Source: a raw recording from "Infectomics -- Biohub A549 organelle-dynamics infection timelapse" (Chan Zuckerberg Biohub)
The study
Live A549 human lung adenocarcinoma cells carrying a fluorescent organelle reporter are imaged in 3D over time on Mantis, a combined label-free and light-sheet microscope, either uninfected or infected with Zika or dengue virus. The collection was made to follow organelles during infection; with this marker, uninfected and dengue (MOI 5) fields are listed.

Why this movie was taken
It is one field of the uninfected control, well B1, with no virus or vehicle added. Top panel: light-sheet fluorescence, green = TOMM20 (mitochondria). A viral sensor (magenta) is listed, but this well shows only background in it, so its cells appear to lack it. Bottom panel: label-free phase of the same field, one plane. 50 frames, 28 min apart, from 4.5 to 27.37 h after the plate's other wells were infected (assuming the archive's time refers to the first frame); 0.189 µm per pixel. Fluorescence is a projection that may not span the cells' whole depth, shown at fixed contrast with gamma 0.7; the brightest parts can saturate. Bleaching, drift and focus were not corrected. Fields of one well may overlap. The field was not chosen for any event and may be uneventful.

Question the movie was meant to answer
How do the mitochondria and the cells look and behave over about 23 h without virus, as a baseline for the infected wells?

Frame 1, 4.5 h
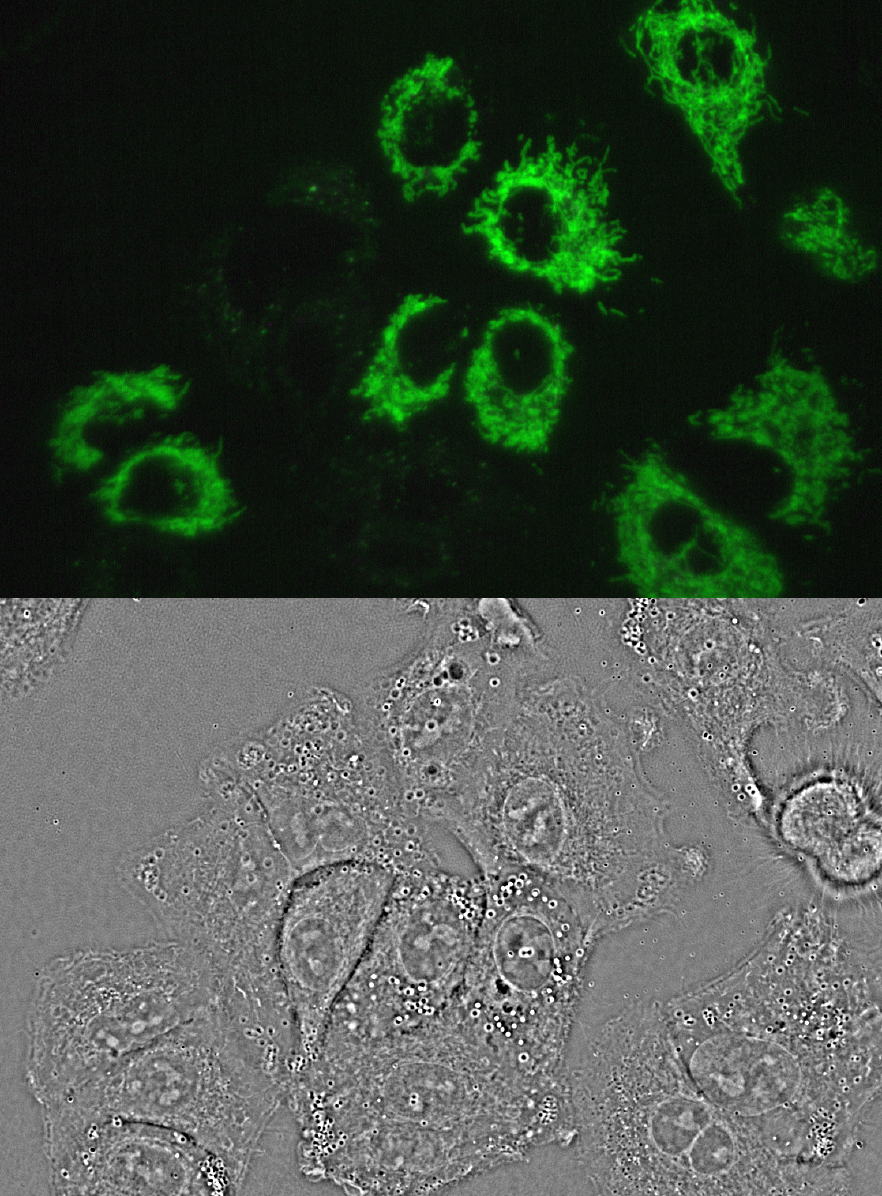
These are A549 cells, a lung adenocarcinoma line with alveolar type II features, growing as a loose epithelial island with open substrate around it. TOMM20 is a receptor of the outer-membrane import complex, so the reporter outlines mitochondria; it shows where they are and how they are shaped, but not their membrane potential or ATP output. In cultured cells generally, motors move mitochondria along microtubules while fusion and fission set their length. With no virus here, the film tests how much this network shifts through migration, division and imaging alone, the baseline against which dengue effects must be judged.

At the start most cells look healthy: they are spread, with intact nuclei and clear nucleoli. Their mitochondria crowd around the nucleus, with separate tubules reaching outward, most clearly in the well-spread cell at the island's upper edge. Several neighbours are nearly dark yet look normal in phase, so they probably express little reporter rather than lack mitochondria. One lower cell holds two abutting nuclei with mitochondria threaded between them, probably after an earlier failed cytokinesis. At the right, a rounded, two-lobed cell held by radial retraction fibres has mitochondria in both lobes, which suggests cytokinesis; later frames should tell. Refractile vesicles, possibly lipid droplets or lamellar bodies, fill some cells.

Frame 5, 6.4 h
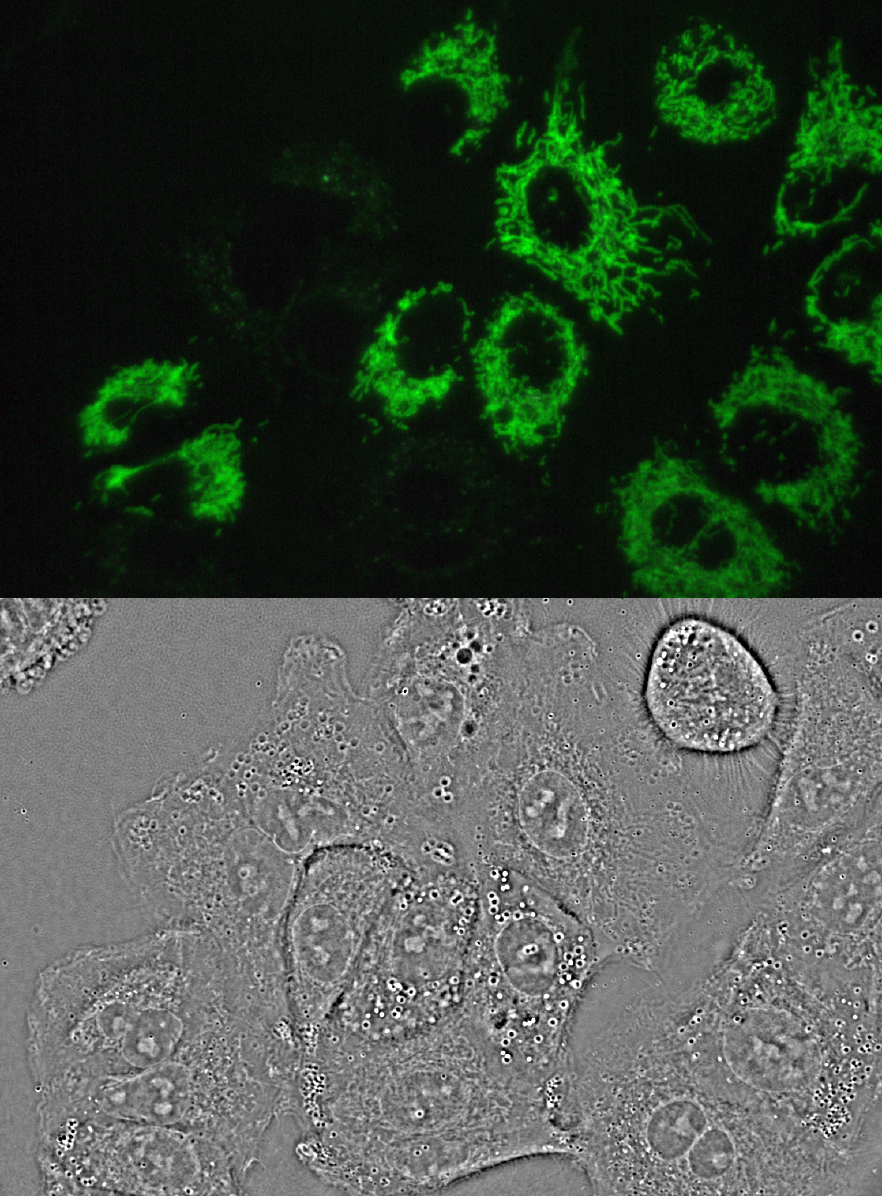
The two-lobed cell was indeed completing cytokinesis. Within one 28-min step its halves flattened into two daughters, and both now have interphase nuclei with nucleoli. Each inherited mitochondria, which have spread from a compact mass into tubules curving around the new nuclei, probably carried outward as the interphase microtubule array re-formed.

A second cell, at the island's upper edge, is now entering mitosis. It was flat and tailed at 5.9 h but has rounded up on retraction fibres, and its nuclear outline is gone. Its mitochondria form a ring of short, separate pieces around a clear centre, which probably holds the chromosomes and spindle. In other cells, CDK1 activates the fission protein Drp1 at this stage, which would explain the fragmentation.

Beside it, the well-spread cell has advanced its lamella into the open gap, and long tubules now reach into it. The binucleate cell is unchanged, so division and spreading alone reshape this network without virus.

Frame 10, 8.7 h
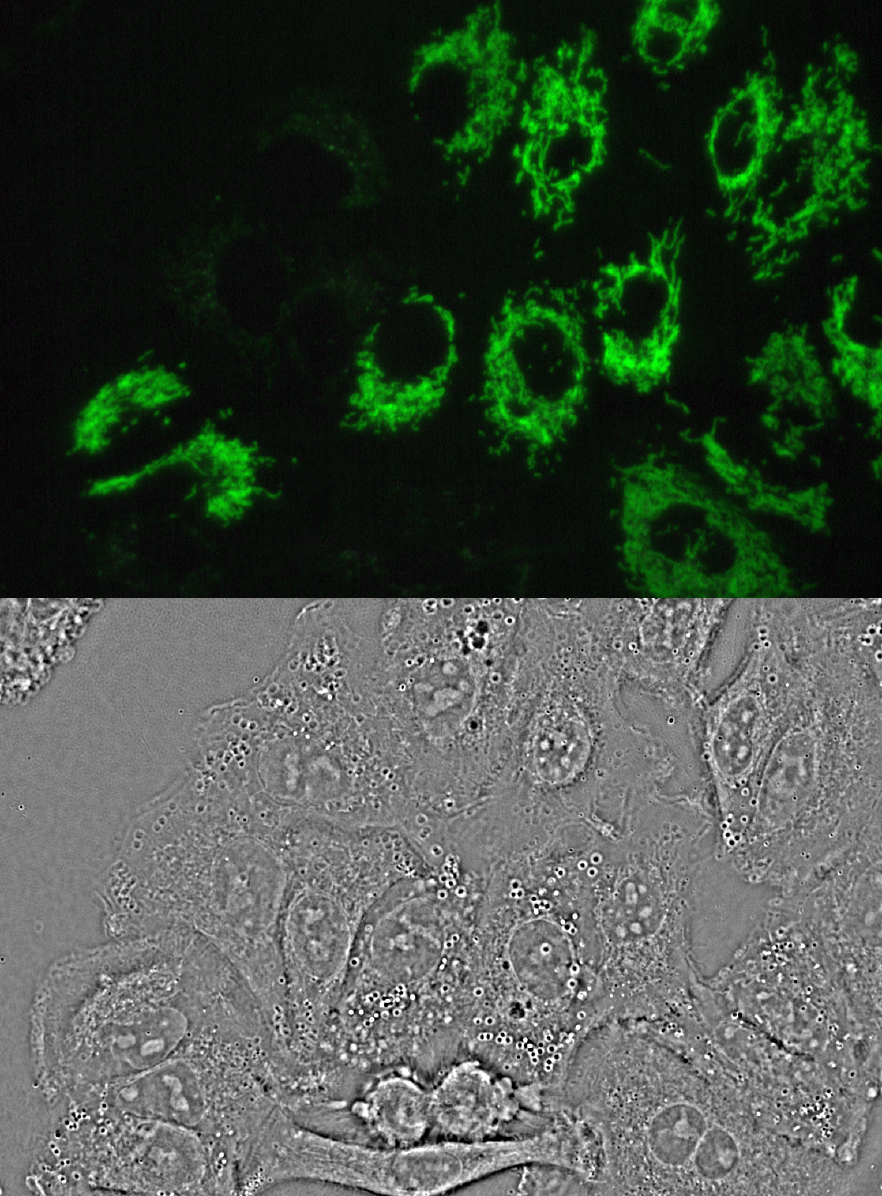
A run of divisions is remaking this part of the island. The ring-shaped mitotic cell had split by 6.8 h. The well-spread neighbour still had an intact nucleus then, was round at 7.3 h and was two flattening daughters by 7.8 h, so rounding through cytokinesis took under an hour. The vesicle-rich cell beside the binucleate one followed, round at 7.8 h and divided by 8.2 h.

The well-spread cell's long tubules became short, scattered pieces at mitosis, then elongated tubules again in its daughters within one frame. By 8.7 h these wrap nuclei with clear nucleoli. This fits fission giving way to fusion as CDK1 activity falls. The vesicle-rich cell's daughters are both dim like their parent, so reporter level passes on with the shared cytoplasm and organelles.

A nearly dark cell, flat at 8.2 h, is now two blebbing lobes, probably in cytokinesis, though dying cells also bleb. The binucleate cell stays in interphase.

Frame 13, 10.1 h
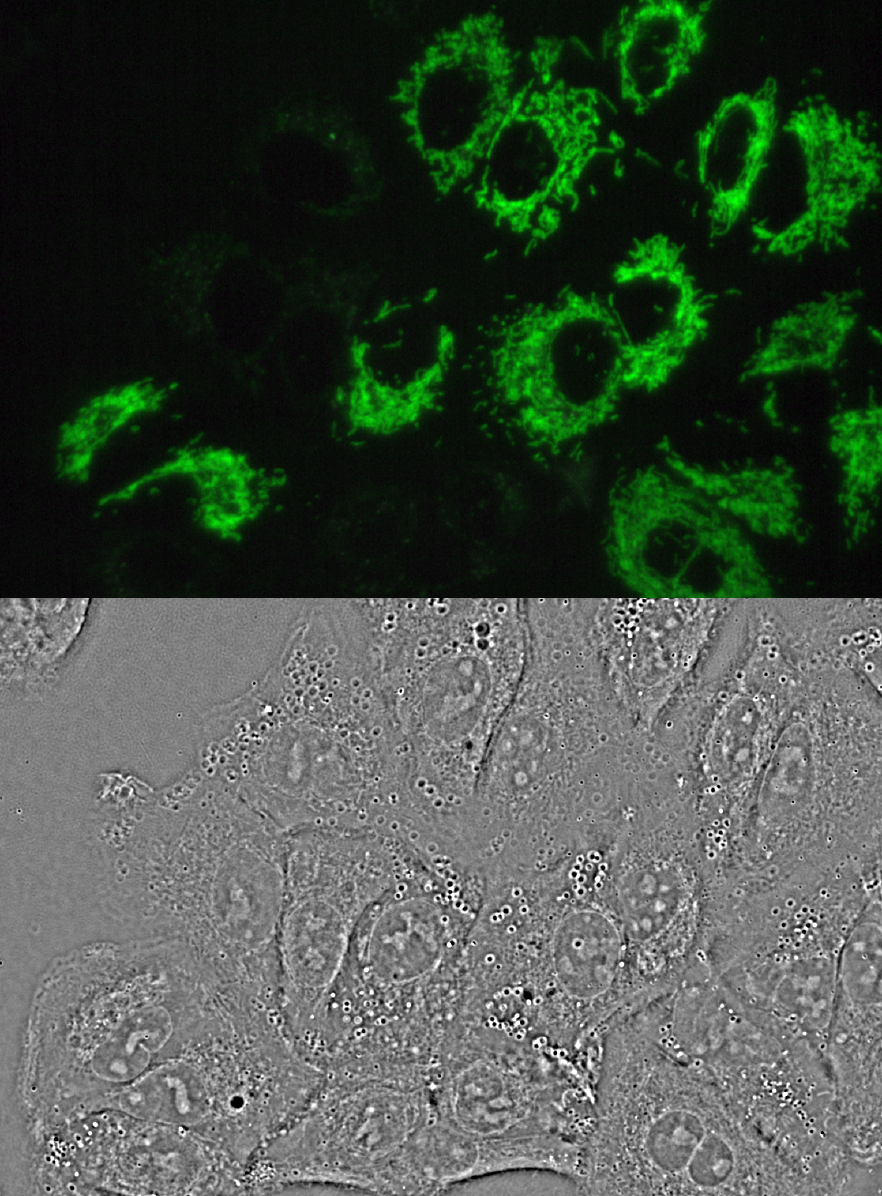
The blebbing cell was dividing, not dying. Its two lobes had flattened by 9.2 h, and by 10.1 h each daughter has a rounded nucleus with clear nucleoli. Late cytokinesis often brings such blebbing, as cortical contractility outpaces membrane attachment. The daughters carry only a faint TOMM20 haze, so low reporter expression again passes through division.

No new cell rounds up here, and the island instead becomes more continuous. The wedge of bare substrate beside the recent daughters shrinks stepwise and is covered by 10.1 h, probably by actin-driven lamellae from the bordering cells.

Mitochondria are repositioned more than remodelled. In the two bright cells that now abut near the island's centre, the nuclei face each other across the contact and most mitochondria gather on the far sides, one ring having become a crescent. Nuclear displacement or microtubule reorganisation could cause this. Tubules and short pieces coexist throughout, and the binucleate cell keeps its threads between nuclei, so perinuclear asymmetry arises without virus.

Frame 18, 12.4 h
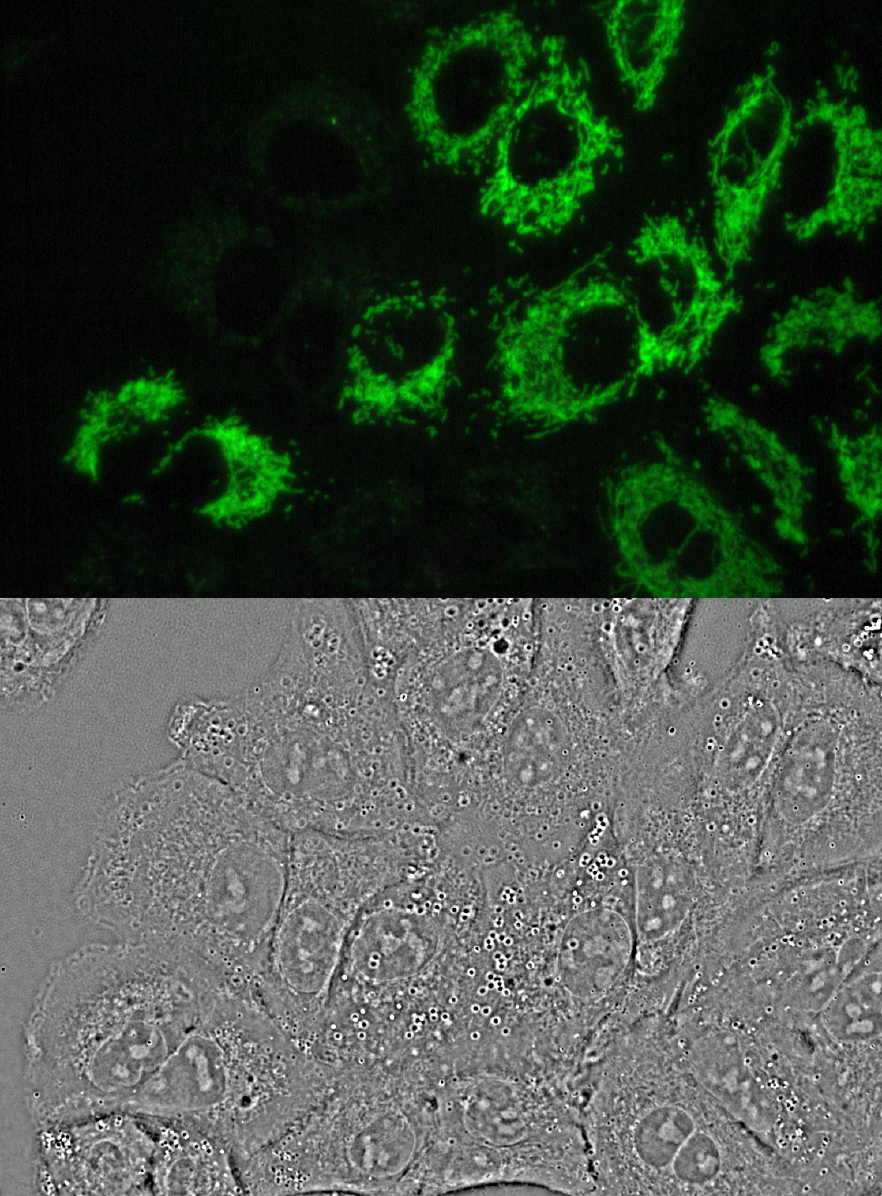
Another unlabelled-looking cell divides while the interphase cells keep rearranging their mitochondria. At the island's lower edge, a nearly dark cell that was flat at 10.6 h is round at 11.0 h, two round lobes at 11.5 h and a pair of flattening daughters by 12.0 h. By 12.4 h nuclei seem to have re-formed. That pace matches the brighter cells, so reporter level has no obvious effect on mitotic timing.

Mitochondrial asymmetry persists in the abutting central pair, so it is not a passing fluctuation. The same layout appears elsewhere: in the cell beside the binucleate one, a compact patch stretches into a band along one side of the nucleus, and a dim cell at the right forms an arc. Motor transport, nuclear movement or cell-shape change could each do this. In the upper-right cell, the ring draws out into a tail of tubules as the cell elongates, probably along realigned microtubules.

The binucleate cell is still in interphase, its mitochondrial thread still between the nuclei.

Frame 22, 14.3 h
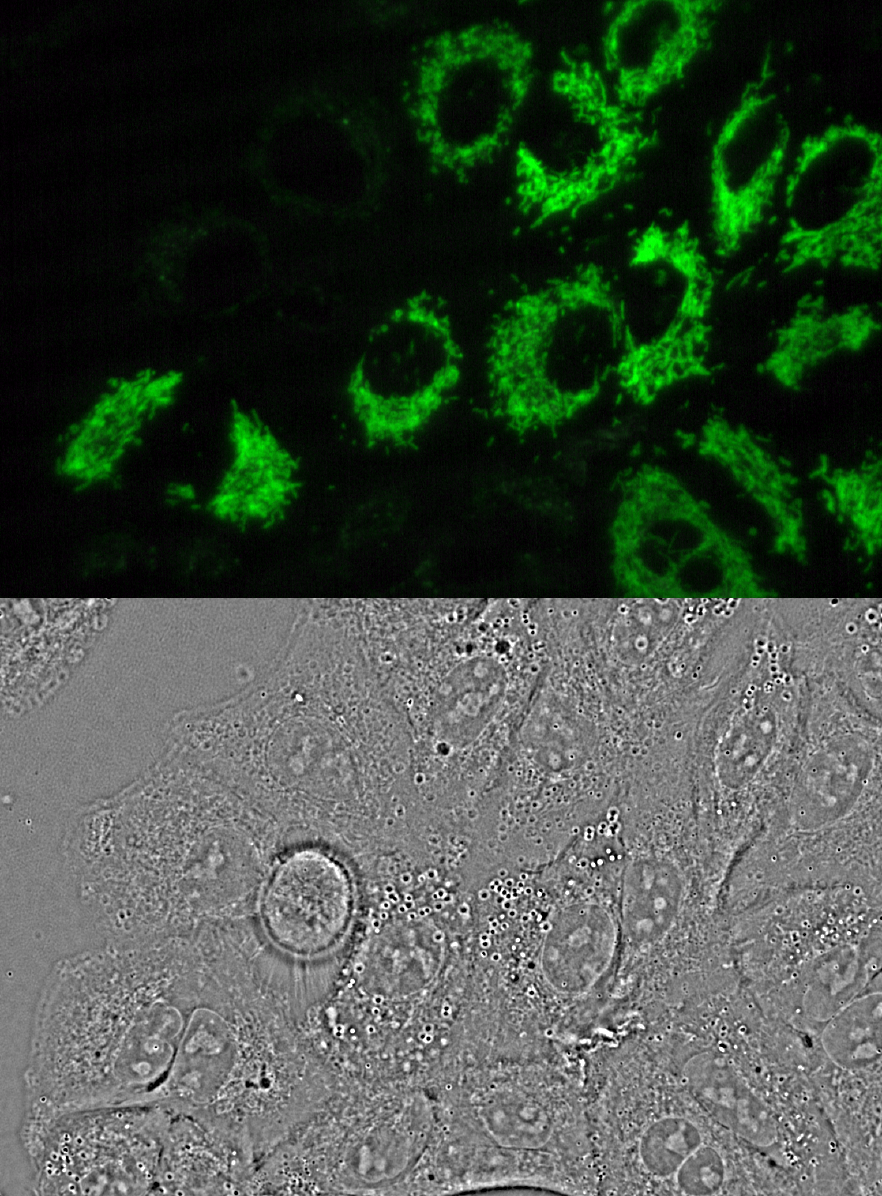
Mitotic entry continues among the weakly expressing cells. The nearly dark cell wedged between the vesicle-rich cell and its dim neighbour at the island's free margin is flat, with a visible nucleus, at 13.8 h. By 14.3 h it has rounded up on retraction fibres, probably through actomyosin cortical tension and loosened adhesions. The nuclear outline is gone, but its chromosomes cannot be staged, and division remains to be seen.

Interphase cells mainly redistribute their mitochondria. In the lower-left pair, whose nuclei abut, the arcs reaching between them withdraw progressively, leaving compact masses on the far sides; in the upper bright pair, one ring opens toward its partner. The central pair keeps its crescents. This polarity across contacts could reflect centrosome position or nuclear crowding, but neither is labelled. Tubules persist, so this is not wholesale fragmentation.

The binucleate cell still keeps mitochondrial threads between its nuclei. Refractile material below the central pair, growing from 12.9 h, could be membrane blebs or cell debris; no neighbouring cell clearly dies.

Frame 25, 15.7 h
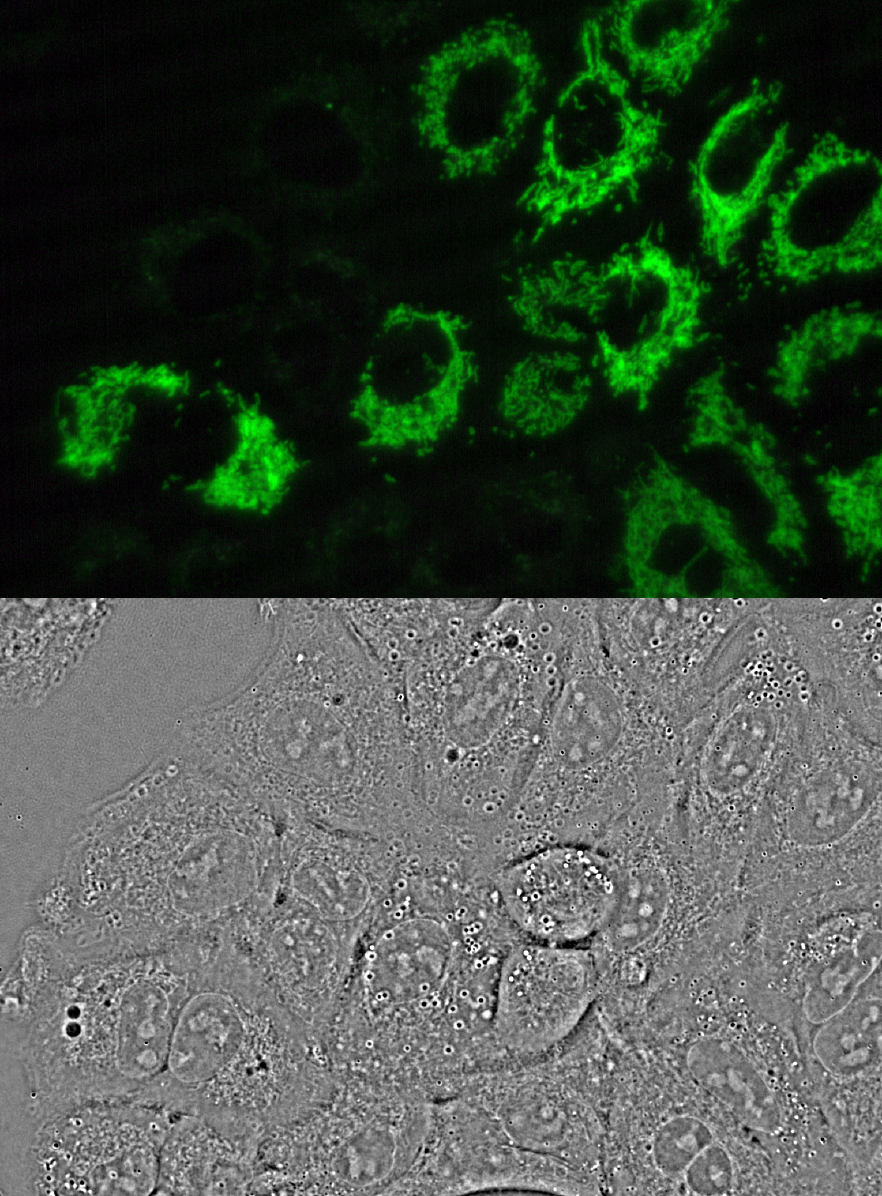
Two more cells divide, one dark and one bright, on the same fast schedule. The rounded, nearly dark cell had split by 14.8 h, and its daughters are now flat with re-formed nuclei. The left cell of the central pair still had a nucleus at 14.8 h, was round and elongated at 15.2 h, probably near anaphase, and is now two daughters. Its mitochondria broke into short pieces at 15.2 h, and both daughters inherited a substantial share, now as short tubules. The refractile vesicles lie mostly in the upper daughter, suggesting uneven inheritance, though the single phase plane could miss some.

The crescents prove reversible. The central partner's mitochondria curl back around its nucleus, the upper cell's opened ring has closed, and one lower-left mass extends an arc toward its neighbour, so the withdrawal I called progressive was temporary. The refractile material below the central pair largely vanished as the cell rounded; it was probably ruffled membrane at that cell's edge rather than debris.

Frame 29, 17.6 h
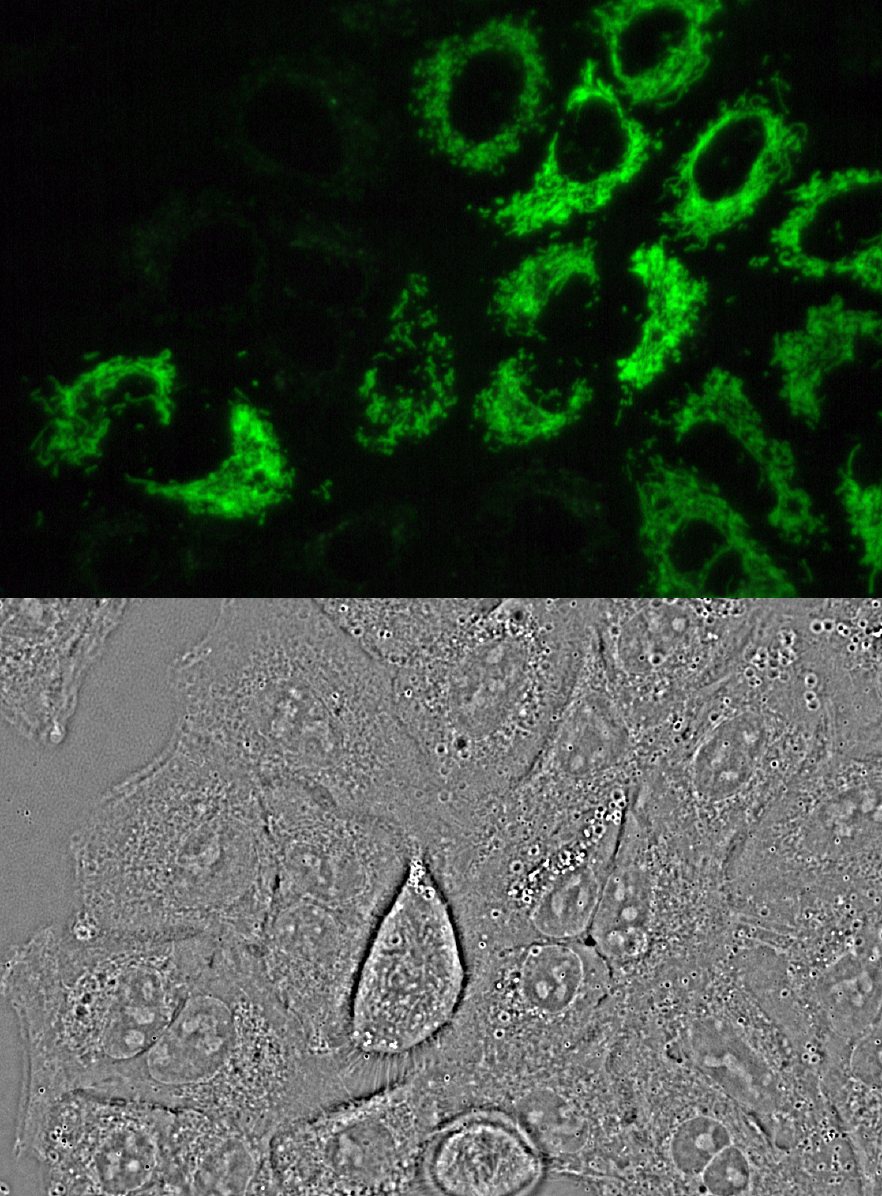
Another bright cell enters mitosis while the latest daughters settle into interphase. The cell between the lower-left pair and those daughters was flat, with a nucleus and a mitochondrial ring, at 17.1 h. By 17.6 h it has contracted into a teardrop, still tapered at one end and trailing retraction fibres at the other. Its network is now scattered short pieces, fitting mitotic fission, but division is not yet visible. A nearly dark, rounded cell now shows at the lower margin, possibly also mitotic.

The new daughters had flattened with nuclei by 16.2 h. Their mitochondria first curve around the nuclei, then gather to one side. Refractile vesicles remain concentrated in the upper daughter, beside its mitochondria, supporting uneven inheritance.

Their bright neighbour's mitochondria have returned to the side facing away from the upper daughter, whose nucleus now lies close to its own. Nuclear crowding is a plausible cause, unproven here. The elongated upper-right cell instead closes its open ring and regains curling tubules.

